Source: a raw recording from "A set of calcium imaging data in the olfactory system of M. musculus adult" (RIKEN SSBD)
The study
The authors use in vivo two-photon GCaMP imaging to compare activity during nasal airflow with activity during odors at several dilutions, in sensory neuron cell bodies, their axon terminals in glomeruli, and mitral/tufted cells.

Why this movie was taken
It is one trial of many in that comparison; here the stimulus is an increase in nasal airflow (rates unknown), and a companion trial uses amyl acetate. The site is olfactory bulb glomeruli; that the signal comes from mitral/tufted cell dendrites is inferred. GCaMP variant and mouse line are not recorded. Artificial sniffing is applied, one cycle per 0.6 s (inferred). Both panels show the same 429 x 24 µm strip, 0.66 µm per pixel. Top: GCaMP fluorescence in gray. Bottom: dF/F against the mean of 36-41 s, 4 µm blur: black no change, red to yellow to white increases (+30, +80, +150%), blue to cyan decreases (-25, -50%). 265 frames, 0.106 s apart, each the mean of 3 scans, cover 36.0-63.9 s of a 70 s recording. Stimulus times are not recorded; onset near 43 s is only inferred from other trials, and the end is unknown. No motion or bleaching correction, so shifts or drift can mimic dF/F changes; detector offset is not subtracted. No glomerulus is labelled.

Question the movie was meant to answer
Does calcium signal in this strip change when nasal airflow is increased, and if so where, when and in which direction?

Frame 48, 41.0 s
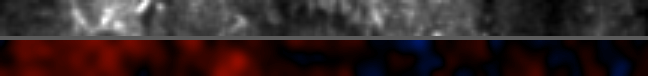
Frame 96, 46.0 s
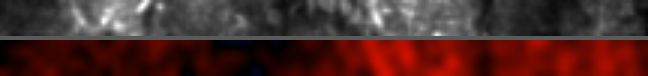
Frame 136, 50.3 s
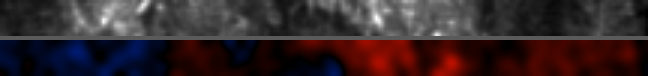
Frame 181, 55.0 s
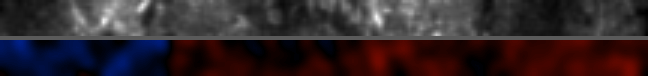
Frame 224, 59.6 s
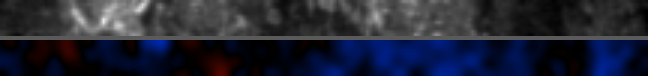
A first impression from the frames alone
Neighbouring patches turn one stimulus into different time courses: phasic, tonic and slowly peaking. The middle patch peaks at once (43.9 s) and has largely collapsed by 45.5 s, although two hot spots outlast the rest of it at 44.7 s. The second neuropil holds its increase and pulses until 56 s. The dim stretch is only moderately raised at 43.9 s and is stronger at 44.7 s. A purely shared movement or light change would not readily give these differences. The middle patch could report the step in flow and the second its continued level, as phasic and tonic channels do in other senses; receptor adaptation or local inhibition could set the difference. An onset puff of contaminating odor that reaches only the middle patch's receptor is a strong alternative.

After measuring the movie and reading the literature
One airflow step, fast and slow fading patches
In one recording, when airflow through a mouse's nose was raised, one patch of the smell centre flared and faded within about two sniffs, while two neighbours faded two to three times more slowly and kept about a fifth to a quarter of their response until the end.

The tests that would establish a cause are missing: repeat airflow trials, down-steps, ramps, cleaned air, a flow or odor trace, and imaging of sensory axons. What follows is one airflow trial (1 of 1) in one strip.

Seen: the middle patch, second neuropil and dim stretch start together at 43.71 s but fade differently. The middle decays with a time constant of 0.84 s (95% interval 0.74-0.94) and keeps 8% of its peak; the dim stretch decays in about 1.6-1.8 s and keeps 18-23%; the second neuropil decays in 2.7 s (2.15-3.49) and keeps 26%. Seven of eight middle bins fall at 0.72-0.90 s; the eighth, at its edge, is 1.61 s, within the dim range. All eight are faster than all 11 second-neuropil bins. Lateral motion is too small, and no fixed curve turns the second neuropil's trace into the middle's. The gray display inflates amplitudes, so first-sniff changes are better taken from the dF/F panel: about 46%, 23% and 20%. Decay rates are unaffected.

Three parts of the first reading need trimming. The second neuropil is not simply tonic. The dim stretch is not a separate slow-peaking class, since peak times overlap. The hot spots are stronger rather than clearly slower.

The companion amyl acetate trial suggests that decay depends largely on the patch: the dim stretch's first six sniffs are nearly identical under both stimuli. Against this, the second neuropil holds 40% under odor but 26% under airflow, and dim decay is a little slower under odor. Receptor adaptation and local inhibition are both possible; neither was tested.

Sniff timing offers a clue. Patches roughly keep their resting phase during the airflow step, with drifts of about 30-50 ms, whereas amyl acetate moves the second neuropil and dim stretch to about -100 ms. The middle stays at -11 ms (-47 to 26) during its transient. This favours an enlarged airflow drive and weakens, without excluding, an unknown odor puff; leftover amyl acetate is unlikely. A rate-of-change channel remains possible, but the dip at flow-off is small.

The source text was unavailable. Its likely identity, Iwata and colleagues 2017, is from memory, and the file label suggests the trial is plotted there. The nearest opened paper, PMC6768483, reports glomeruli that differ in responding to flow or pressure. What may be new is adjacent patches fading at different rates after one airflow step: a real, single-trial case of a known kind.

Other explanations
1. Contaminating odor puff reaching the middle patch's receptor, about 25%. For: brief, at onset, mainly one patch; no air-quality record. Against: middle sniff phase unchanged in the transient, whereas amyl acetate shifted N2 and dim. Not decisive: about four sniffs, and another odor could share the resting phase. Residual amyl acetate itself under 5%: it hardly excites the middle patch, and it reverses the dim patch's phase.

2. Flow overshoot at valve opening read through patches with different sensitivity, about 14%. For: all three patches have an early peak; flow trace unknown. Against: decay rates differ, and no fixed curve maps N2 onto the middle. May combine with adaptation.

3. Movement, focus, bleaching or indicator non-linearity, about 4%. Against: shift controls, preserved rhythms, level-matched test. Depth movement cannot be measured in one plane.

4. Rate-of-change (phasic) channel in the middle patch, about 15%, overlapping the best explanation. For: 8% left at the end. Against or missing: only a small dip at flow-off, no ramps or repeats.

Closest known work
NEAREST, PMC6768483 (opened): sensory-axon glomeruli in the ventral lateral mouse bulb respond to clean-air and vacuum flow changes, attributed to pressure change, with dorsal glomeruli unresponsive. Same: glomeruli differ in response to a flow step. Left as new: neighbouring patches (output dendrites, inferred) fading at different rates after one airflow step; not seen in the passages read.

PMC3027679 (opened): rat mitral/tufted cells under imposed flow, including deodorised air. Same: flow drives output activity. Differs: electrophysiology; no fast and slow patches in the passages read.

PMC12506969 (opened): mice discriminate airflow rates; interneuron calcium imaging. Differs: behaviour and inhibitory cells.

PMC13116878 (opened): resting glomerular activity is partly airflow driven and glomerulus-specific; steady levels, not steps.

PMC3610170 (opened): mitral/tufted odor responses decline with sniff number in awake mice; odor.

PMC6597857 (opened): clean-air inhalation responses in 9.5% of superficial tufted cells and no mitral cells; single inhalations.

PMC11908152 (opened): glomerular output with intra- and interglomerular inhibition; odor.

PMC4672005 (opened): mitral/tufted temporal profiles change with odor adaptation.

PMC3240484 (abstract only): odor inputs have glomerulus-specific durations and rise times; the same kind of diversity, for odor.

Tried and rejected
Lateral movement: too small. One shared signal through a fixed gain or indicator curve: rejected by level matching. Residual amyl acetate: rejected for the middle patch by weak odor excitation and for the dim patch by phase. Separate "slowly peaking" class: rejected, peak times overlap N2. Hot spots with own slow kinetics: near-proportional decay. Display and averaging: the gray black level inflates amplitudes, so the dim patch looked larger than N2 (gray) when it is not in the dF/F panel; normalised shapes and taus are unchanged. Each frame is the mean of 3 scans (0.106 s), much shorter than the taus; the six-frame running mean used for fitting can delay peaks and slow the middle's apparent decay, which would understate rather than create the contrast. The 4 µm blur and patch averaging cannot create it, but may explain the edge bin at 1.61 s. The excerpt begins 7.7 s before the rise, so it does not create the transient. Zero-lag pulse correlations between N2 and dim (-0.90 in air, +0.96 in odor) led to the phase measurement in a check. PMC8474653 could not be opened.

